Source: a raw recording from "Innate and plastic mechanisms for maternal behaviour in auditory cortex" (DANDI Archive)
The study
The authors image calcium in excitatory or inhibitory neurons of the auditory cortex of female mice while playing tones, recorded pup distress calls, or calls with altered tempo, to ask how much call sensitivity is innate and how experience with pups and oxytocin shape it.

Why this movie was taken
It is one of many recordings, not chosen for what it shows. NV108 (C57BL/6) is a pup-naive virgin female, never co-housed with pups, a control for hearing calls under the microscope on three consecutive days; this is day 3. Prototypical calls (the most common interval between syllables; files j5b, j6b) and a non-prototypical call (j1a) were played; sound times are not stored. One grey panel: in vivo two-photon imaging of a calcium indicator (type not recorded) in excitatory neurons, brighter as calcium rises with firing. The clip is 58.11 s, 228 frames at about 3.9 per second, an excerpt (raw frames 339-572 of 1220). A 7-frame (1.8 s) running mean and slight smoothing blur brief events; fine flicker is photon noise. Contrast is fixed; motion and bleaching are uncorrected. Scale and orientation are unknown.

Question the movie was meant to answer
Do excitatory neurons in a naive virgin's auditory cortex change in brightness while prototypical and non-prototypical calls are played, and which ones?

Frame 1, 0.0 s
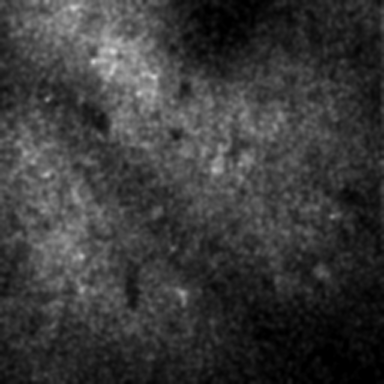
Excitatory neurons of the auditory cortex fill this tissue with cell bodies embedded in neuropil, the felt of their dendrites and axons. When such a neuron fires, voltage-gated channels admit calcium, the indicator binds it and brightens, and the signal decays over hundreds of milliseconds to seconds as pumps clear the ion. Sound reaches these cells through the cochlea, brainstem and thalamus, while local inhibition, which is unlabelled here, limits how many respond. In other work, pup experience and oxytocin strengthen cortical responses to distress calls; this naive virgin tests what sensitivity exists without co-housing, although she has now heard calls on three days.

At this moment the network looks mostly quiet or sparsely active. Diffuse neuropil signal dominates, and only a few probable somata stand out, notably one near the middle of the field and a fainter one beside the dark far margin. Small bright points and short threads in the brightest neuropil are probably dendrites or axons. The dark gaps and elongated shadows are probably blood vessels, which hold no indicator and block light. One frame cannot separate firing from strong indicator expression or uneven illumination, so this serves as a reference: a neuron must brighten and then fade relative to its surroundings to count as active.

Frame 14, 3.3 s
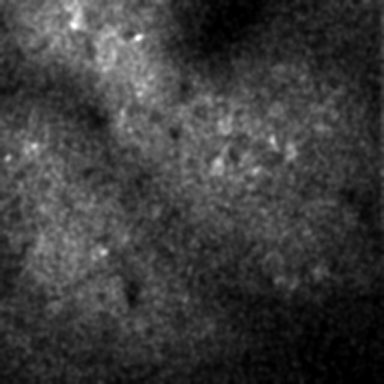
Several excitatory structures brighten almost together late in this interval, and the neuropil around them rises slightly too. Two spots near the left margin strengthen by about 2.3–2.8 s. By 3.3 s others stand out: two in the brightest neuropil, one in the lower left, and a small cluster beside the mid-field cell. Most are smaller than that cell, so they are probably dendrites, axons or parts of somata. Their onsets fall within about one second, and the neuropil gains roughly 3%, so a shared input such as a call is possible, but sound times are unknown and the rise is weak beside the individual structures.

Brain movement is an unlikely cause here. The field shifts by well under one pixel, and the vessel shadows and small dark profiles, perhaps nuclei, unlabelled cells or small vessels, keep their places, with changes in their sharpness no larger than photon noise. The mid-field cell stays bright throughout, which favours strong indicator expression over a brief transient. Fading against these stable landmarks would support firing.

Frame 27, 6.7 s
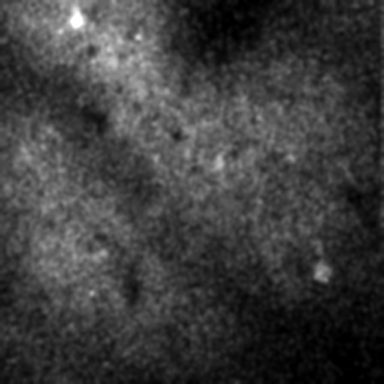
A set of excitatory structures probably fires together, and one neuron among them goes on firing. Two structures beside the mid-field cell, one in the lower left and one near the upper vessel shadow within the brightest neuropil are all strongest at about 3.8–4.6 s, then fade over roughly two to three seconds, as expected when pumps clear calcium after firing. Their quick rise and slower decay suit calcium better than a passing change of focus. At its peak the outer mid-field structure is about soma-sized, so I now favour a cell body over a process there.

The neuron in the brightest neuropil near the field edge brightens with them but does not fade: it is intense by 4.1 s, shows a fork and a thin process, probably dendrites, around 4.4–5.1 s, and stays bright, suggesting repeated spikes. A rounded soma beside the dark far margin, faintly visible at the start, climbs from about 5.2 s and is still bright at 6.7 s. The neuropil follows weakly, up about 4% near 4 s and higher again by 6.7 s.

The brain begins to move at about 5.5 s, by roughly one pixel, so the first episode precedes any movement while the soma's rise overlaps it. Without sound times neither can be tied to a call.

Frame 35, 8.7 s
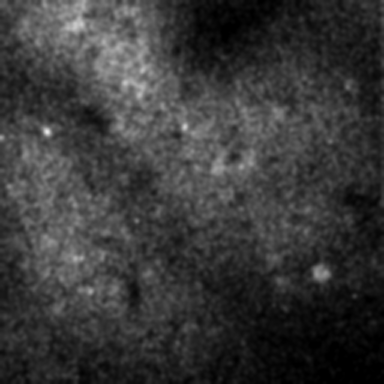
The neuron near the field edge loses its signal abruptly while the brain moves, so this is not a clean end to its firing. It stays intense until about 7.7 s, becomes rounder and shifts outward, then drops almost to its surroundings within about half a second by 8.7 s. Calcium clearance may contribute, but a fall this sharp coincides with a vertical movement of about two pixels from 6 to 8.7 s, during which the fine tissue texture also matches its usual pattern less well. Part of the cell probably left the plane, and my inference of repeated spikes up to the end is less secure.

As it goes, small structures brighten, one near the left margin and one next to the dark mid-field profile. Both are smaller than a soma, so they are probably dendrites or axons, active or shifted into view. The rounded soma beside the dark far margin loses the short process above it, probably a dendrite, while staying bright.

The neuropil rises across most of the field, by about 8% near 7 s, and falls back by 8.7 s. Movement of the tissue could add to this, but locomotion also raises ongoing activity in auditory cortex in other work (PMC10499203), so the animal may simply have moved. A sound response cannot be excluded.

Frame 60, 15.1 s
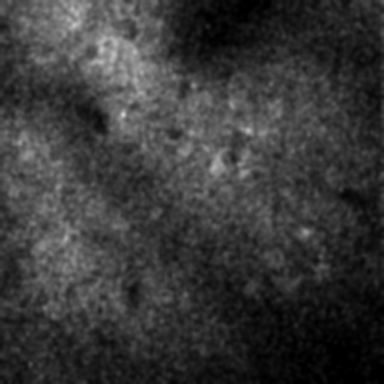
The rounded soma beside the dark far margin loses its signal slowly, most simply as calcium is cleared after its firing stops. It holds until about 9.7 s, dims through 11.8 s and nearly merges with its surroundings by 13.1 s, leaving a faint trace at 15.1 s. A decline over several seconds rules out steady strong expression alone. The brain settles back by about 11 s and then barely moves, so lost focus is a weaker explanation for most of this fade.

Small structures keep taking turns. The bright point near the left margin fades by about 11–12 s, one in the brightest neuropil peaks around 10.8–11.8 s, and by 14.1–15.1 s others appear beside the vessel shadow, near mid-field and above the faded soma. The dark profiles keep their places and contrast within photon noise, which favours brief local calcium in dendrites or axons over a changing depth, although the smallest of these spots are hard to separate from noise. The neuropil dips about 3% below its usual level near 10 s and then stays flat, so no population-wide response to a call is evident.

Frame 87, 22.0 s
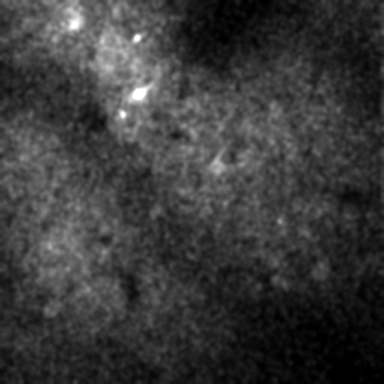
A group of excitatory structures, all within the brightest neuropil, lights up in quick succession in the clearest candidate for firing so far. The point nearest the vessel shadow rises from about 18.9 s, the neuron near the field edge from 19.5 s, and a third structure from 20.5 s, which expands by 22.0 s into an intense, elongated body with a tapering process, probably a small soma with a dendrite or a thick dendritic segment. The outer point near the upper shadow follows from about 20.5–21 s. Bursts of spikes admitting calcium would explain these rises. The field-edge neuron and the outer point also brightened together near 4 s, so they may share an input, possibly a call.

Movement does not explain the surge: the field shifts by only a fraction of a pixel, the dark profiles hold their contrast within noise, and the mid-field cell stays visible with no comparable surge. The neuropil elsewhere climbs only about 3–4%, from a low at 20.5 s to just above its usual level at 22.0 s. Decay over the following seconds will be the further test.

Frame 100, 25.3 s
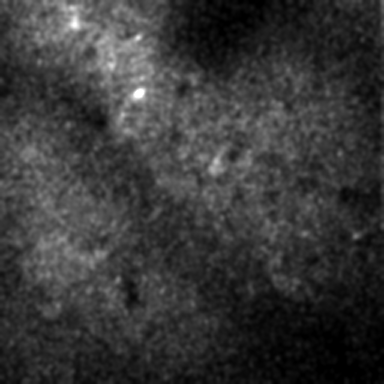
The excitatory group in the brightest neuropil does not shut off together, so its members probably stop firing, or clear calcium, at different times. The point nearest the vessel fades first, mostly by 23.6 s, and the outer point dims over several seconds from about 23 s. The intense body holds until about 23.0 s, then loses its tapering process and shrinks to a rounded core that is still very bright at 25.3 s. Thin processes, with more membrane per volume, usually clear calcium faster than larger compartments, which fits that order. The core sits at the display ceiling, so a decline inside it would be hidden; its persistence suggests continued spiking, slow clearance or strong expression.

A small structure in the lower left, probably a dendrite or part of a soma, brightens from about 22 s, peaks around 23.0–23.6 s and is nearly gone by 25 s, and the outer mid-field structure brightens weakly with it. With the field-edge neuron and the outer point, these are the same four sites that were bright together near 4 s, so they may share an input or belong to connected cells, although two coincidences could be chance. The dark profiles and vessels stay put, so a changing depth is not needed. The neuropil rises only about 1–2%, slightly more in the brightest part.

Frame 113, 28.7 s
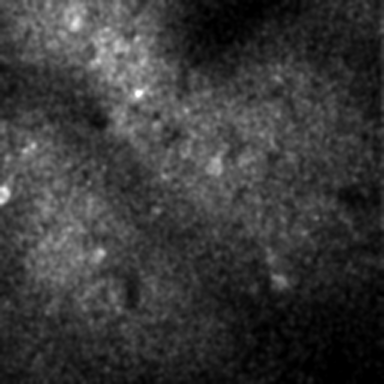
An excitatory neuron at the left margin gives the clearest cell-body signal so far. It is barely visible at 27.1 s, a bright ring by 27.6 s and brighter still by 28.7 s. The ring probably marks indicator-filled cytoplasm around a nucleus that largely excludes it, and spiking that loads the soma with calcium would produce this rise.

The compact lower-left structure also brightens modestly by 27.6 s, followed around 28.2 s by a soma with a short process beside the dark far margin. This soma is not the one that faded around 13 s but a neighbour about two cell diameters away, whose own site stays dim. Shared input could recruit such separated cells, or they could simply fire independently. A focal shift is unlikely to reveal them: the field moves by less than half a pixel, and the vessels and dark profiles keep their places and contrast within photon noise.

The bright core in the brightest neuropil shrinks only gradually and remains intense, so prolonged calcium elevation or strong expression fits better than one brief transient. The neuropil as a whole does not rise.

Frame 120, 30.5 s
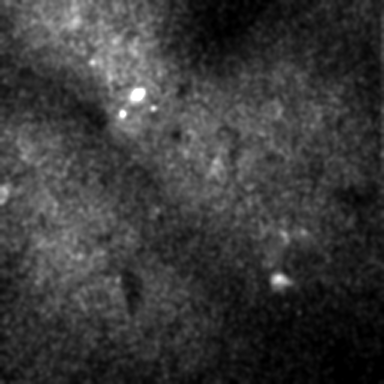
Two structures of the group that lit up around 19–22 s brighten again, so spiking has probably resumed there. The persistent core swells from 28.9 s into an intense, elongated body by 29.7 s, the point nearest the vessel returns at 29.2 s and strengthens, and a small neighbour joins by 29.7 s. The field-edge neuron and the outer point do not join this time, which argues for separate cells or processes rather than one unit. The soma beside the dark far margin also climbs steadily through 30.5 s.

Over the same interval the left-margin neuron dims part of the way and the lower-left structure mostly disappears, so cells in this small patch of cortex rise and fall independently. A return of the focal plane to an earlier depth could in principle do the same, but the slit-like vessel, the dark profiles and the fine texture do not change beyond noise, and the field is displaced by less than half a pixel. The neuropil stays flat. Local calcium changes are therefore the better reading.

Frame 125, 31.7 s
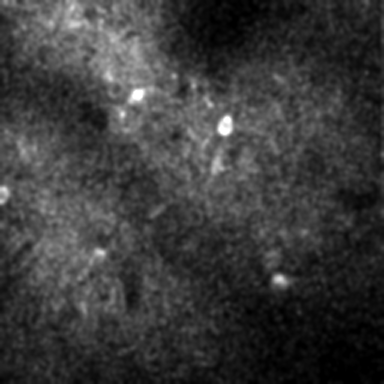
An excitatory neuron just above the mid-field cell produces the strongest cell-body signal so far, probably from a burst of spikes loading its cytoplasm with calcium. A ring replaces an inconspicuous dark profile at 31.0 s, then brightens steadily until its centre is largely filled in by 31.7 s. The initially dark centre is probably the nucleus, and its filling could be nuclear calcium, out-of-focus cytoplasmic light or display saturation. The running average stretches the onset, so the true rise may be faster.

Thin processes nearby brighten with it, one above and one oblique below, beginning at about 31.2 s. They are probably this cell's dendrites, loaded by spikes spreading back into them, though the connection to the soma is not resolved. The group in the brightest neuropil dims, its small neighbour nearly disappears, and the lower-left structure begins to brighten again while the left-margin ring persists. The two last also brightened around 27 s, which could mean shared input. The mid-field cell beside the new neuron changes little and the vessels and dark profiles hold still, so firing explains this rise far better than a change of focus. No call link can be tested.

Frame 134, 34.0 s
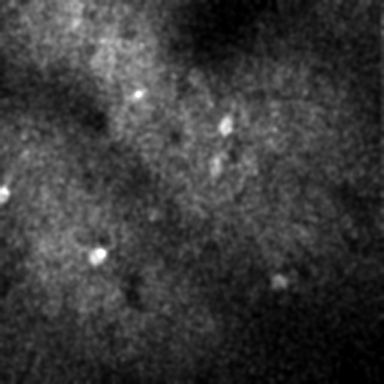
The neuron just above the mid-field cell ends its burst. It sits at the display ceiling from about 31.5 to 33.5 s, which hides the exact peak, then dims by 34.0 s without shifting sideways, a quick rise and slower fall that suit spiking followed by calcium clearance. The thin processes beside it fade first, the oblique one by 33.3 s, as expected if they are its dendrites, because thin processes clear calcium faster than a soma.

As it fades, the lower-left structure grows into an intense, roughly soma-sized, two-lobed body by 33.3 s and stays bright. My earlier reading of a process or part of a soma now leans toward a cell body loading with calcium. The left-margin neuron strengthens with it from about 32 s and its ring fills in. Their repeated pairing could reflect shared input. The bright core and the soma beside the dark far margin dim meanwhile, so the cells do not act as one.

The neuropil rises by only about 2% around 32–33 s, and the vessels and dark profiles stay in place. A strong field-wide response to a call is therefore absent, but a small shared drive alongside these three neurons is possible.

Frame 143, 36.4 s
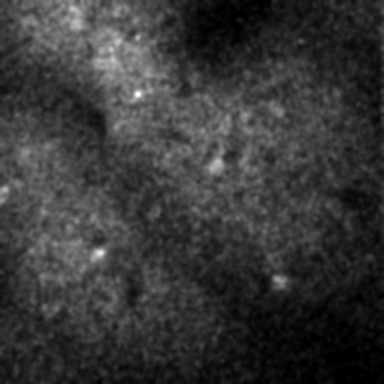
Three separated excitatory neurons lose signal together, probably because their spiking has stopped and pumps are clearing calcium. The cell just above the mid-field cell fades fastest, between 33.5 and 35.3 s, leaving a faint tapering outline by 35.8 s that almost merges with the neuropil by 36.4 s. That outline stays in place, as did the faint ring before its rise, which supports a calcium transient in a soma that was in focus throughout.

The left-margin neuron dims from a filled body back to a ring by about 35.6 s, so its earlier filling was probably cytoplasmic glare, nuclear calcium or display saturation. The lower-left body loses one lobe by about 35.3 s but keeps a bright core.

The core in the brightest neuropil, bright since about 21 s, has shrunk to a small point by 36.4 s. The mid-field cell and the soma beside the dark far margin persist, and the vessels and dark profiles do not change beyond noise, so these declines are specific to particular cells rather than a loss of focus.

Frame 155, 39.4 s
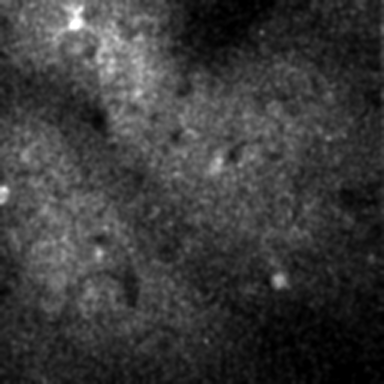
The excitatory neuron near the field edge, within the brightest neuropil, probably begins firing again, and its processes light up with it. A faint patch there at 36.4 s becomes compact by 38.4 s, then an intense, small body by 39.4 s, with a fork of probable dendrites on one side and thin curved ones on the other. Spikes spreading back into dendrites could load all of these with calcium, and the same cell showed a similar fork when it was bright near 4.5 s.

The left-margin neuron dims to a ring by 37.4–37.9 s, then brightens and partly fills by 39.4 s, perhaps from renewed spiking. The lower-left structure rises only weakly with it: it fades until about 37.9 s and only a small core recovers, which weakens my case for shared input. The core in the brightest neuropil, bright since about 21 s, finally merges with its surroundings by about 37.6 s.

The slit-like profile and the curved dark line beside it, probably a vessel and a capillary, hold still, so these are local calcium changes. The soma beside the dark far margin stays bright. The neuropil rises by about 2%, a little more around the field-edge neuron, so there is no strong field-wide response.

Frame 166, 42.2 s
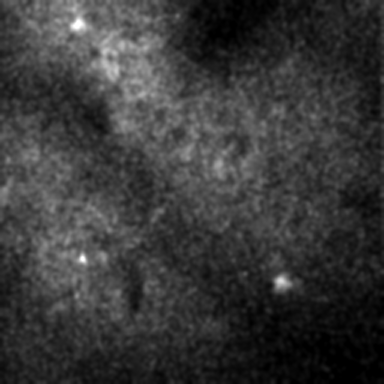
Excitatory structures turn over again, and brain movement starts to complicate the picture only toward the end. In the lower left, the small core fades by about 40.4 s. Nearby, one compact point emerges by 39.9 s and is gone by 42.2 s, while a second appears at 41.0 s and strengthens. Both are smaller than a soma, so they are probably dendritic or axonal cross-sections active in turn. The first appears before the tissue moves; the second rises as the field shifts by about one pixel from 40.8 s, a shift small beside a soma but enough to matter for a thin process.

The soma beside the dark far margin is the best firing candidate: it brightens from 39.9 s to its highest level of the clip so far at about 41.0–41.7 s, then eases, more than a one-pixel shift would be expected to produce in a body this size. The left-margin neuron dims from 40.5 s and almost disappears by 42.2 s. The body near the field edge loses its forked processes but keeps a bright core, consistent with faster dendritic clearance. The neuropil shows no shared surge.

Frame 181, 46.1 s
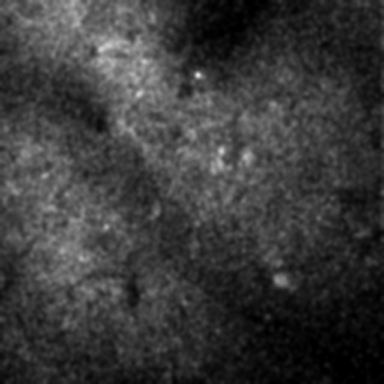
The brain makes its largest movement of the clip so far, about two pixels around 42.5–44 s, so changes here are poor evidence for firing. The mid-field cell dims and recovers across it, as does the lower-left point, which weakens around 43.3 s and returns by 44.5 s. Even the dark profile beside the mid-field cell loses contrast and regains it, which tissue movement explains best.

The excitatory neuron near the field edge probably ends its episode. Its compact core swells by 43.0 s, stays intense until 44.0 s, then falls sharply by 44.8 s and is gone by 45.6 s. Calcium clearance could do this, but the fall begins as the tissue moves back, and the cell also vanished during the movement near 8 s.

After the tissue settles at about 44.5 s, a small point at the upper shadow's edge appears at 45.1–45.6 s and is bright by 46.1 s, and a small lobe brightens at the upper side of the mid-field cell. Both are much smaller than a soma, and because they rise in a still field they are probably dendrites or axons taking up calcium. The soma beside the dark far margin dims slowly. The neuropil climbs gradually, to about 4% by 46.1 s, without a sharp shared surge.

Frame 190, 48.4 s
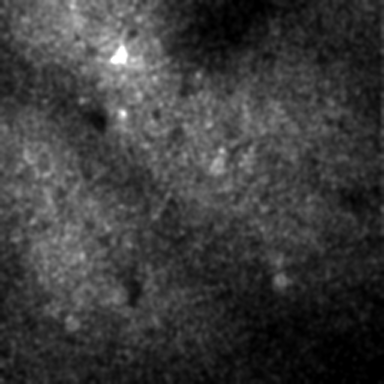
A probable excitatory cell body in the brightest neuropil lights up strongly for the first time in this clip, most simply because a burst of spikes has loaded it with calcium. It is indistinct from its surroundings at 47.6 s, bright by 48.1 s and an intense triangle by 48.4 s; its tapering tip suggests the base of a dendrite. It is not the elongated body that was bright from 21 to 37 s, which lies about two cell diameters away and stays dim now. The point nearest the vessel rises from about 46.5 s and strengthens alongside it, as it did near 20 and 30 s when the elongated body was its partner, so its partners change.

The field shifts by less than one pixel and the dark profiles keep their contrast within noise, so firing explains the triangle better than refocusing. The small point at the upper shadow's edge fades after 47 s, and the upper mid-field lobe peaks at about 46.8 s and dims by 48.4 s, brief courses that suit dendritic or axonal calcium. The neuropil around the triangle rises by nearly 10%, and elsewhere it stands about 3–4% above its usual level, so a modest shared increase accompanies this episode, with no sound times to say why.

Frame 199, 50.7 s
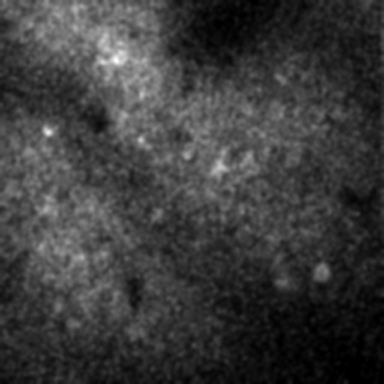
The excitatory cell in the brightest neuropil ends its episode. It stays intense until 49.9 s while its tapering tip retracts from view, becomes a bright ring at 50.2 s and is much dimmer by 50.7 s. The ring supports a soma with an indicator-poor nucleus. Display saturation may have hidden an earlier decline, so the calcium could have been clearing for longer. Short straight extensions flank its base at 48.6–49.9 s, either basal dendrites or a smear along the scan lines. The point nearest the vessel again fades first, mostly by about 49.7 s.

The rounded soma beside the dark far margin that was bright from 6 to 12 s returns at 49.4–49.7 s and brightens through 50.7 s, while its longer-lasting neighbour dims. The small point across the vessel shadow near the left margin also returns with it, at the same site as near 8 s. Shared firing could explain this repeated pairing. Movement is a real alternative, because the tissue is shifting by about one pixel in much the same direction as on that earlier occasion. The neuropil is about 5% above its usual level, without a sharp surge.

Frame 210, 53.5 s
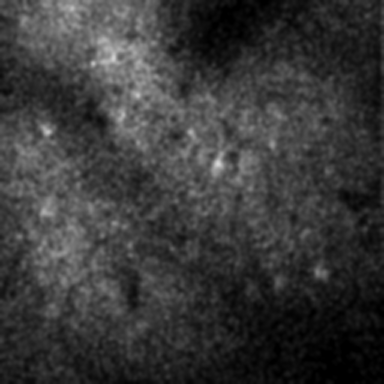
Several separated excitatory structures brighten or stay bright, then lose signal almost together, which fits spiking followed by calcium clearance. A triangular body on the far side of the vessel shadow is the best firing candidate: it rises from 50.4 s to a peak around 51.7–52.2 s, then fades by 53.5 s. The bright point near the left margin, a smaller point on the opposite vessel edge and the returning soma beside the dark far margin hold until about 52.5–53.0 s, then dim; the edge point nearly disappears and the soma shrinks to a ragged core.

The shared loss could be partly mechanical, because the field slides back by about one pixel between 51 and 53 s and the mid-field cell changes from branched to compact. The triangular body's rise and fall do not simply follow that slide, and the dark profiles stay within noise. The 1.8 s averaging prevents a precise decay estimate. In the brightest neuropil, the earlier cell's remaining signal sinks into its surroundings by about 51.7–53 s, completing its decline. The neuropil stays about 4% above its usual level until 52.5 s and then falls with these structures, so a modest shared drive is possible.

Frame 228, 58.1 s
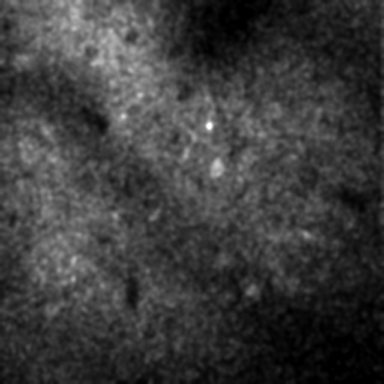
The mid-field excitatory neuron probably fires a burst here, its clearest rise and fall in this clip. It becomes a soma-sized ring by 55.3 s, brightens in place to a peak near 56.6 s with a process, probably a dendrite, extending from it, then dims by 58.1 s while keeping its rounded outline. A ring that fills and fades without moving fits calcium entering and leaving a soma in focus. The same cell has been faintly bright nearly throughout, so strong indicator expression probably accounts for its steady part and this burst adds to it.

As it fades, an intense point appears just above it by 57.3 s and strengthens, with a thin process attached. It is much smaller than a soma, so it is probably an active dendrite or axon. Beside the dark far margin a third small body is bright from about 54 s as the returning soma finishes fading. The field drifts by only about one pixel, and the vessels and the curved dark line keep their places.

The neuropil rises again at 57–58 s, by about 5% overall and more in its brightest part. The clip therefore shows sparse cellular firing over modest, slow swings of the neuropil, with no link to either call type possible.

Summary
Excitatory neurons of auditory cortex receive sound through the thalamus, and local inhibition limits how many fire. Firing admits calcium, which brightens the indicator until pumps clear the ion. Over 58 s this network showed sparse activity in individual cells over small, slow swings of the neuropil, which rose about 2–8% near 4 and 7 s, 32–33 s, 46–52 s and 57–58 s. Candidate episodes came from a neuron near the field edge (3–8, 20–30 and 38–45 s), an elongated body in the brightest neuropil (21–37 s), a triangular soma elsewhere in it (48–51 s), a neuron just above the mid-field cell (31–36 s), the lower-left body (4, 23 and 31–37 s), the left-margin neuron (27–42 s, with dips), two neighbouring somata beside the dark far margin (one at 5–13 and 49–55 s, the other at 28–53 s) and the mid-field cell (54–58 s). The tissue moved by one to two pixels at about 6–9, 41–44 and 49–53 s. Outside those times the vessels and dark profiles held their places within photon noise, so calcium explains most of the changes better than focus. The neuron above mid-field is the strongest case for firing.

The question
The movie answers this partly. Individual excitatory neurons do change brightness, most convincingly the neuron just above the mid-field cell, which rises from a ring at 31.0 s to the display ceiling at 31.5–33.5 s and nearly merges with its surroundings by 36.4 s, in still tissue. The triangular soma (48.4 s), the lower-left body (33.3 s), the left-margin neuron and the mid-field cell (56.6 s) are also good candidates. Weaker ones overlap movement: the field-edge neuron's losses near 8.5 and 44.5 s, and the far-margin soma that returns near 50 s. Whether any change followed calls, or differed between prototypical and non-prototypical calls, is not answered, because sound times are missing. Few cells are bright at once, in keeping with the sparse sound responses of awake rat auditory cortex, where fewer than 5% of neurons fire strongly at any instant (PMC2214813). The neuropil swings could be sound-driven, but similar ones of a few percent occur in other recordings from this mouse, and movement or arousal could cause them.

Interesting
1. The field-edge neuron, the outer point near the upper vessel shadow, the lower-left body and a structure beside mid-field brighten together near 4 s and again, more loosely, at 20–24 s. They could share input, possibly from the same call, or coincide by chance; onsets across the clip are no more clustered than random timing would give. I have low confidence in shared input. Aligning many repeats to sound times would test it.

2. The neuron above mid-field goes from a dark-centred ring to a nearly filled body while thin processes beside it brighten and fade with it. These may be its dendrites, loaded by back-propagating spikes, and a strong burst may also have raised nuclear calcium, which can influence gene expression. Out-of-focus light or display saturation could equally fill the centre. My confidence is moderate for the dendrites and low for the nucleus. A nuclear-targeted indicator and unsaturated raw data would test it.

3. One soma beside the dark far margin stays bright from about 28 s to past 50 s, with peaks near 30 and 41 s, while its neighbour is active only before and after. The long signal could be repeated firing or slow clearance; constant expression alone cannot explain the peaks or its dim start. I am moderately confident it fires repeatedly. Cell-attached recording during imaging, plus a calcium-independent reference marker, would distinguish these.

